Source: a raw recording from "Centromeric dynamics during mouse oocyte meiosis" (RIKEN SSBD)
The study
A collection of confocal time-lapses of mouse oocytes in meiosis, on SUMO, PIAS ligases, Sgo2 and PP2A at centromeres, and on centromeric cohesion.

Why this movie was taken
It is one of several recordings of tagged SUMO proteins; others show non-conjugatable (ga) SUMO2 and SUMO3, or UBC9, the SUMO-conjugating enzyme. Going by the folder name, this oocyte expresses SUMO2 in its conjugatable (gg) form, which can be attached to other proteins. Green is the tagged SUMO2; magenta is not named for this set and is probably H2B-mCherry (chromosomes). Where the two overlap the image looks whitish. One panel, a maximum projection of 10 planes 2.7 µm apart, so depth is lost. 15 frames about 9.41 min apart, 0 to 131.7 min; field 30 µm, 0.085 µm per pixel. The stage at the first frame is not recorded, and no treatment is mentioned. This is one of two recordings in the session, probably consecutive parts. Jumps of the whole field are probably re-centring. Smoothed, gamma 0.8, one fixed contrast per channel; bleaching is uncorrected. One frame is missing and black.

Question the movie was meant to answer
Where is tagged SUMO2 in the oocyte relative to the chromosomes, and does its distribution or brightness change over time?

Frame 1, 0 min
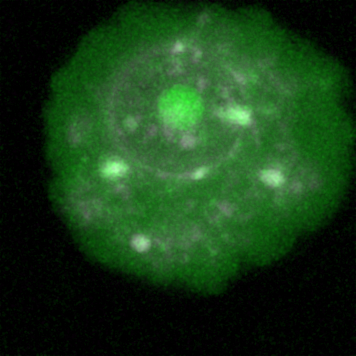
A mouse oocyte rests in meiotic prophase I with its chromosomes inside a large nucleus, the germinal vesicle, until CDK1 activation breaks the envelope down and the chromosomes condense onto a spindle. SUMO2 is a small modifier: UBC9, often helped by PIAS ligases, joins its exposed diglycine end to lysines on target proteins, and SENP proteases remove it. The tagged SUMO2 here is conjugatable, but its signal does not separate free from attached protein. The experiment follows where this pool sits relative to chromatin as meiosis proceeds.

The oocyte appears to be still at the germinal vesicle stage. The SUMO2-filled body is about 25 µm wide, which fits a nucleus rather than a whole oocyte (roughly 75–80 µm), so the dark surround is cytoplasm, with far less SUMO2. Inside, a thin chromatin rim about 12 µm across encloses a SUMO2-poorer area, probably the large nucleolus with perinucleolar chromatin. SUMO2 is concentrated on several compact chromatin clumps, perhaps pericentromeric heterochromatin, although other chromatin patches carry little. It also fills a chromatin-poor sphere nearly 4 µm wide, possibly a nuclear body; because the planes are projected, it may lie above or below the nucleolus. Individual condensed chromosomes are not yet visible.

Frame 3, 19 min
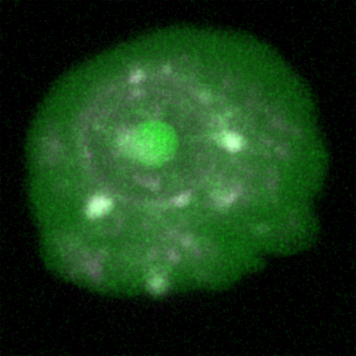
The germinal vesicle still holds SUMO2 in: the signal drops sharply at the nuclear border, so the envelope is probably intact as a barrier and meiotic breakdown has not begun. The chromatin has not resolved into individual chromosomes either.

The nucleus is nevertheless mobile. Its outline smooths on one side while an indentation remains on the other, and a SUMO2-bearing clump reaches the nuclear edge by 9 min and stays there at 19 min. The other clumps shift less, by different amounts, so the nucleus may be rolling and deforming as well as rearranging its chromatin. In growing and fully grown mouse oocytes, actin and myosin stir the cytoplasm and agitate the nucleus and its condensates, while microtubules mostly dampen this motion [PMC9424315]. That is a plausible cause here, although neither filament is labelled.

The SUMO2-filled sphere persists at just under 4 µm. Chromatin clumps beside it look bright at 9 min but softer at 19 min, which the widely spaced planes could produce as they move in depth. SUMO2 thus keeps the same two sites, chromatin clumps and sphere, with no clear lasting gain or loss.

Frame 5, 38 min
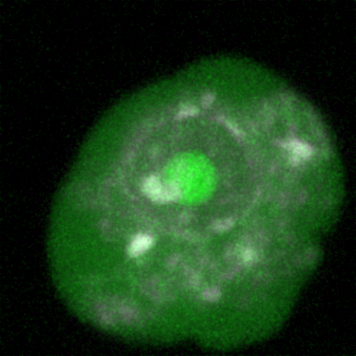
The oocyte remains in prophase arrest, or at least before breakdown: the germinal vesicle still retains SUMO2 behind a sharp border, and its chromatin has not resolved into separate chromosomes. The envelope stays flexible. By 38 min one flank is flattened and shallow notches appear elsewhere, as expected if cytoskeletal forces push on a soft nucleus, yet the nucleus as a whole keeps nearly the same size and oval shape, about 27 by 23 µm.

Chromatin clumps move independently within it. One SUMO2-bearing clump travels from near the nucleolar rim toward the nuclear periphery, its distance from the sphere growing from about 6 to 9 µm, mostly by 28 min, while another holds at about 7 µm. Nuclear rolling could contribute. The clump that had reached the border now appears to lie inside it.

Chromatin beside the sphere brightens again by 28 min and curves along it at 38 min, favouring movement in depth over SUMO2 loss at 19 min. The sphere remains chromatin-poor and widens slightly, from about 3.8 to 4.2 µm. It may be growing, or a plane may now cross nearer its middle. Neither site has lost SUMO2: the brightest chromatin still carries about three times the nucleoplasmic level.

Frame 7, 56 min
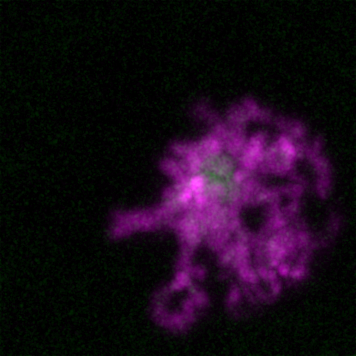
The oocyte resumes meiosis: its germinal vesicle breaks down between 47 and 56 min, releasing the retained SUMO2. At 47 min the nuclear border is still sharp, yet the SUMO2 sphere is gone and the brightest chromatin has fallen from about three times the nucleoplasmic level to about 1.6 times. Chromatin-poor nucleoplasm meanwhile brightens by roughly 40–50%. SUMO2 therefore appears to redistribute from bound sites into the nucleoplasm before breakdown, perhaps through deconjugation or nuclear-body disassembly driven by rising CDK1 activity. The sphere itself could still have moved out of the imaged planes, but that would not explain the simultaneous change at the clumps and in the nucleoplasm.

By 56 min the border and nucleolar chromatin rim are gone, and SUMO2 away from the chromosomes falls to near background. Dilution into the roughly 30-fold larger cytoplasm could explain much of this; gradual bleaching could not, though SUMO2 loss may add to it. A weak, uneven SUMO2 signal stays on the chromosomes, and a brighter diffuse patch 3–4 µm wide lies among them. It may be a sphere remnant or leftover nucleolar material. No distinct centromeric foci are seen.

Chromatin has condensed into thick arms and loops. One ring nearly 5 µm across is probably a bivalent held by two crossovers.

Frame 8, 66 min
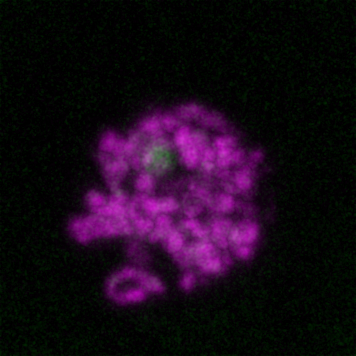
The oocyte is now in early prometaphase I, and its chromosomes keep condensing and drawing together. The chromatin resolves into shorter, blockier, more distinct bodies, and the whole set narrows from nearly 20 to about 17 µm across. Condensin loading and histone modification under CDK1 probably drive the compaction. Early microtubules or actin may gather the chromosomes, but neither is labelled. Most of the displacement is shared by all the chromosomes, so it says little about individual movement.

The ring persists as a sharper, flatter loop with a short tail, while the chromatin strand joining it to the mass has faded to a haze. This supports a separate bivalent with two crossovers.

SUMO2 outside the chromosomes stays near background, with no sign of recovery. Its residual patch, however, becomes rounder and tighter, about 2.1 µm wide, in a chromatin-poor gap. It therefore behaves like a body that survives or re-forms after breakdown, though its link to the earlier sphere is unproven. A weak SUMO2 signal also follows most of the chromatin, including the ring, with uneven patches but no consistent centromere-like pairs. Breakdown has thus left two SUMO2 pools on or near the chromosomes, a diffuse chromosomal one and the compact body.

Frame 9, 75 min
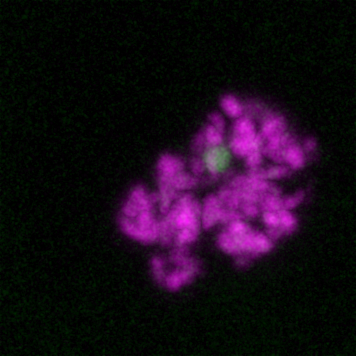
The chromosomes continue to compact in prometaphase I. The chromatin gathers into thicker blocks with clearer gaps between them, probably condensed bivalents, some overlapping in the projection. The set still spans about 17 µm, so the bivalents shorten and regroup rather than draw further together. Most of the roughly 4–5 µm displacement is shared, but blocks also change their relative positions, perhaps through early spindle microtubules, which are unlabelled.

The looped bivalent now lies closer to the main mass and looks like a U, open toward it. Tilting or overlap could hide the closed side, so its two-crossover identity is less certain than at 66 min.

The SUMO2 body becomes rounder, sharper and brighter, about 1.9 µm wide, and largely travels with the chromosomes, one side overlapping chromatin. Its brightening opposes bleaching, suggesting condensation or renewed SUMO2 recruitment, though better focus could contribute. A weak, diffuse SUMO2 signal also persists along most of the condensed chromatin at several times the surrounding level. It forms no clear centromeric foci, and the cytoplasm around the set stays near background.

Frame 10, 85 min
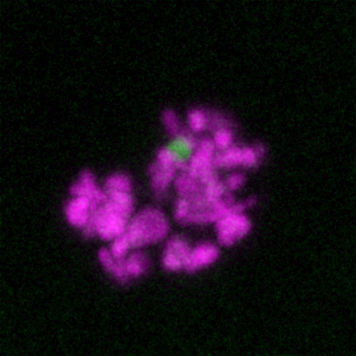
The oocyte remains in prometaphase I, and its chromosomes are being sorted into more separate units without yet lining up on a plate. The bivalents look shorter and better defined: several at the edge of the set now stand out as single rods or compact blocks. The set still spans about 17 µm, but a clear gap opens between one group of bivalents and the central mass. This fits uneven pushing by growing microtubules, which are unlabelled. Most of the 4 µm shift is again common to the whole set.

The U-shaped bivalent now looks like a narrow V, touching a neighbour, so its two-crossover identity remains unsettled.

The SUMO2 body persists and tightens to about 1.6 µm. It moves roughly 1.5–2 µm relative to the chromosomes, to near the edge of the set, where chromatin overlaps only its rim. It is therefore probably a body beside the chromosomes rather than a chromosomal domain. Its peak signal rises by about 30% while its summed signal hardly changes, so the same SUMO2 has probably packed more tightly rather than been joined by much more. Diffuse SUMO2 on the chromosomes is also slightly stronger, in step with their compaction. No centromeric foci are distinct.

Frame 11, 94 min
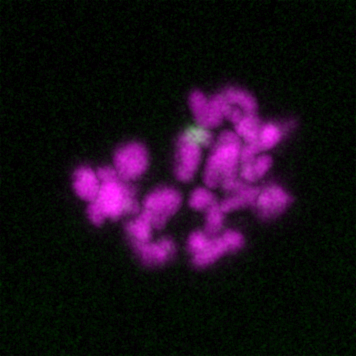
The oocyte is in prometaphase I, and its bivalents are separating from one another into individual units. The crowded central mass opens into rods and rounded blocks with dark gaps between them. One bivalent, about 3 µm wide, stands out from its outlying group, and a small loop appears at the opposite edge. The set widens from about 17 to nearly 19 µm, reversing the earlier gathering. In mouse oocytes, chromosomes are known to move along the surface of a spherical early spindle toward its future equator before aligning [PMC12457643]. That could explain this spreading, although the microtubules are unlabelled, and rotation of the set could contribute. No plate has formed.

The SUMO2 body persists at about 1.4 µm and stays with the same rod, shifting less than 1 µm so that it now overlaps the rod's tip. It looks paler mainly because of this overlap, as its own peak signal falls only slightly. Mouse centromeres lie near chromosome ends, but a single focus argues against general centromeric SUMO2. It could be attached there or merely lie above or below. The other bivalents still carry weak, diffuse SUMO2, a little less than at 85 min.

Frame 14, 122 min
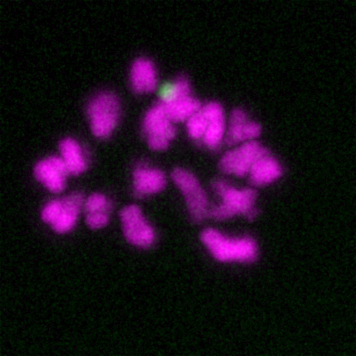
The bivalents keep individualising and spread outward, a typical rearrangement of mid-prometaphase I. The set widens from about 19 to 21 µm. A chromatin-poor centre is already opening at 103 min, while the crowded outlying group breaks into separate rods and pairs later, between 103 and 122 min. About 16–18 bodies can now be distinguished, approaching the mouse complement of 20 bivalents, many around the rim with a few nearer the middle. In other mouse oocytes, chromosomes gather around the equator of the early spindle as a prometaphase belt before their homologues are stretched toward opposite poles [PMC12457643]. This arrangement fits that process, though the projection could hide chromosomes above or below and the spindle is unlabelled.

The diffuse SUMO2 on the chromosomes fades by roughly 60% between 94 and 122 min, until only faint traces remain, while the chromatin label grows brighter. The SUMO2 body behaves differently: it narrows from about 1.4 to 1.1 µm but keeps its peak brightness, so simple bleaching is unlikely to explain the chromosomal loss. Deconjugation or release could. The body's summed signal holds at 103 min and is about a quarter lower by 122 min, so it then shrinks rather than dims. It leaves the tip of its former rod by 103 min, then partly overlaps the end of another chromatin block at 122 min, which weakens the case for stable attachment to one centromere. The other bivalents show no distinct centromeric SUMO2.

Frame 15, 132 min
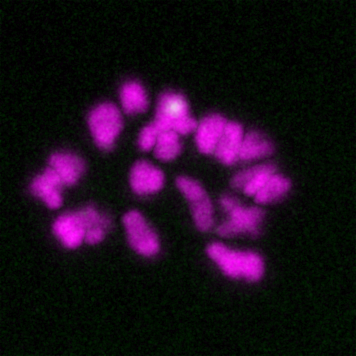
The oocyte stays in prometaphase I, and its bivalents keep the open, belt-like arrangement with no plate. The set widens a little further, from about 21 to 22 µm in 9 min, so the outward spreading continues at a pace similar to before. Most bivalents shift together by 1–1.5 µm, but the round one near the centre barely moves and some neighbours turn or close up. Such local adjustment fits early, unstable microtubule contacts on an unlabelled spindle.

The SUMO2 body now lies wholly over the end of the chromatin block whose edge it met at 122 min, having shifted about 1 µm relative to it. It is slightly smaller, about 1.05 µm, with the same peak brightness, and looks whitish only because of the overlap. It may have docked near a centromere, or simply lie above or below the chromatin. Diffuse SUMO2 on the other bivalents is now barely above its surroundings.

Overall, SUMO2 changes from a nuclear pool enriched in chromatin clumps and a sphere, through a weak chromosomal pool that later fades, to one compact focus that persists for over an hour. The movie shows no general centromeric SUMO2 by this stage, though weak foci could escape detection.

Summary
A mouse oocyte holds its chromosomes in a germinal vesicle until rising CDK1 activity dissolves the envelope and lets them condense and meet the spindle. From 0 to 47 min this nucleus retains SUMO2 behind a sharp border, while its outline deforms and its chromatin clumps move. Until 38 min SUMO2 is enriched in several clumps and a chromatin-poor sphere that widens from about 3.5 to 4.2 µm. At 47 min the sphere is no longer visible, clump enrichment has roughly halved and the nucleoplasm is brighter. By 56 min the envelope barrier has failed and SUMO2 away from the chromosomes is near background, probably mostly through dilution into the cytoplasm. A weak SUMO2 signal stays along the chromosomes to about 94 min, then fades by 122–132 min. Chromosomes condense and gather to about 17 µm by 66–85 min, then individualise and spread to about 22 µm by 132 min, still widening. This resembles the prometaphase belt known from other mouse oocytes [PMC12457643], but no spindle is labelled and no metaphase plate forms. One SUMO2 body persists beside or over chromatin, narrowing from about 2.1 to 1.05 µm between 66 and 132 min while its peak brightens to 85 min and then holds.

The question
The movie answers it partly. Before breakdown, SUMO2 fills the nucleus and concentrates on some chromatin clumps and in the sphere (0 and 38 min). Afterwards most of this signal disappears, leaving a weak diffuse pool on the chromosomes and one focus among or over them (75 and 94 min), then almost only the focus (132 min). Distribution and brightness therefore change clearly, first between 38 and 56 min and again between 94 and 122 min. Dilution, deconjugation and degradation cannot be separated, because the tag reports free and attached SUMO2 alike. Two oocytes with non-conjugatable SUMO3 also show enriched chromatin clumps, so such enrichment alone does not prove conjugation. Their chromosomal signal fades within about 20–30 min of breakdown, sooner than the 40 min or more seen here, which suggests that conjugation helps retain SUMO2 on chromosomes, although SUMO2 and SUMO3 are not identical. No general centromeric SUMO2 appears, but centromeres are unlabelled, planes are widely spaced and weak foci could be missed. Metaphase and anaphase are not reached.

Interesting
1. The sphere lies within the nucleolar rim in projection at 0 and 38 min, despite nuclear movement. It may be a SUMO-rich body on or in the nucleolus. SUMO is known in the nucleolus and on pericentromeric heterochromatin of mouse oocytes, which normally lack PML bodies, and proteotoxic stress moves it into large nuclear-speckle compartments [PMC9194678]. Confidence is low to moderate; finer z-sections with nucleolar, SC35 and coilin markers would test this.

2. SUMO2 appears to leave the sphere and clumps by 47 min, before the nuclear border fails. Clump enrichment also drops just before breakdown in an oocyte with non-conjugatable SUMO3 and in one with UBC9, so it may reflect a general change in nuclear binding rather than deconjugation alone. Confidence is moderate to high for the clumps, lower for the sphere, which could have moved in depth. Faster, deeper imaging with an envelope-permeability reporter, SENP or CDK1 inhibition, and non-conjugatable SUMO2 would help.

3. A single SUMO2 body persists for over an hour after breakdown, changing chromosomal neighbours before ending over one chromatin block. A second SUMO2 oocyte also keeps one shrinking body, which ends away from chromosomes; the two non-conjugatable SUMO3 oocytes keep no lasting one. In the recording that probably follows this one, the focus moves off the chromatin and disappears, which argues against lasting centromeric docking. It could be a sphere remnant or a newly formed protein assembly. Persistence is well supported, but origin is not. Photoconverting the sphere would test descent; centromere co-labelling, endogenous SUMO2/3 staining and repeats would test docking and tag artefacts.

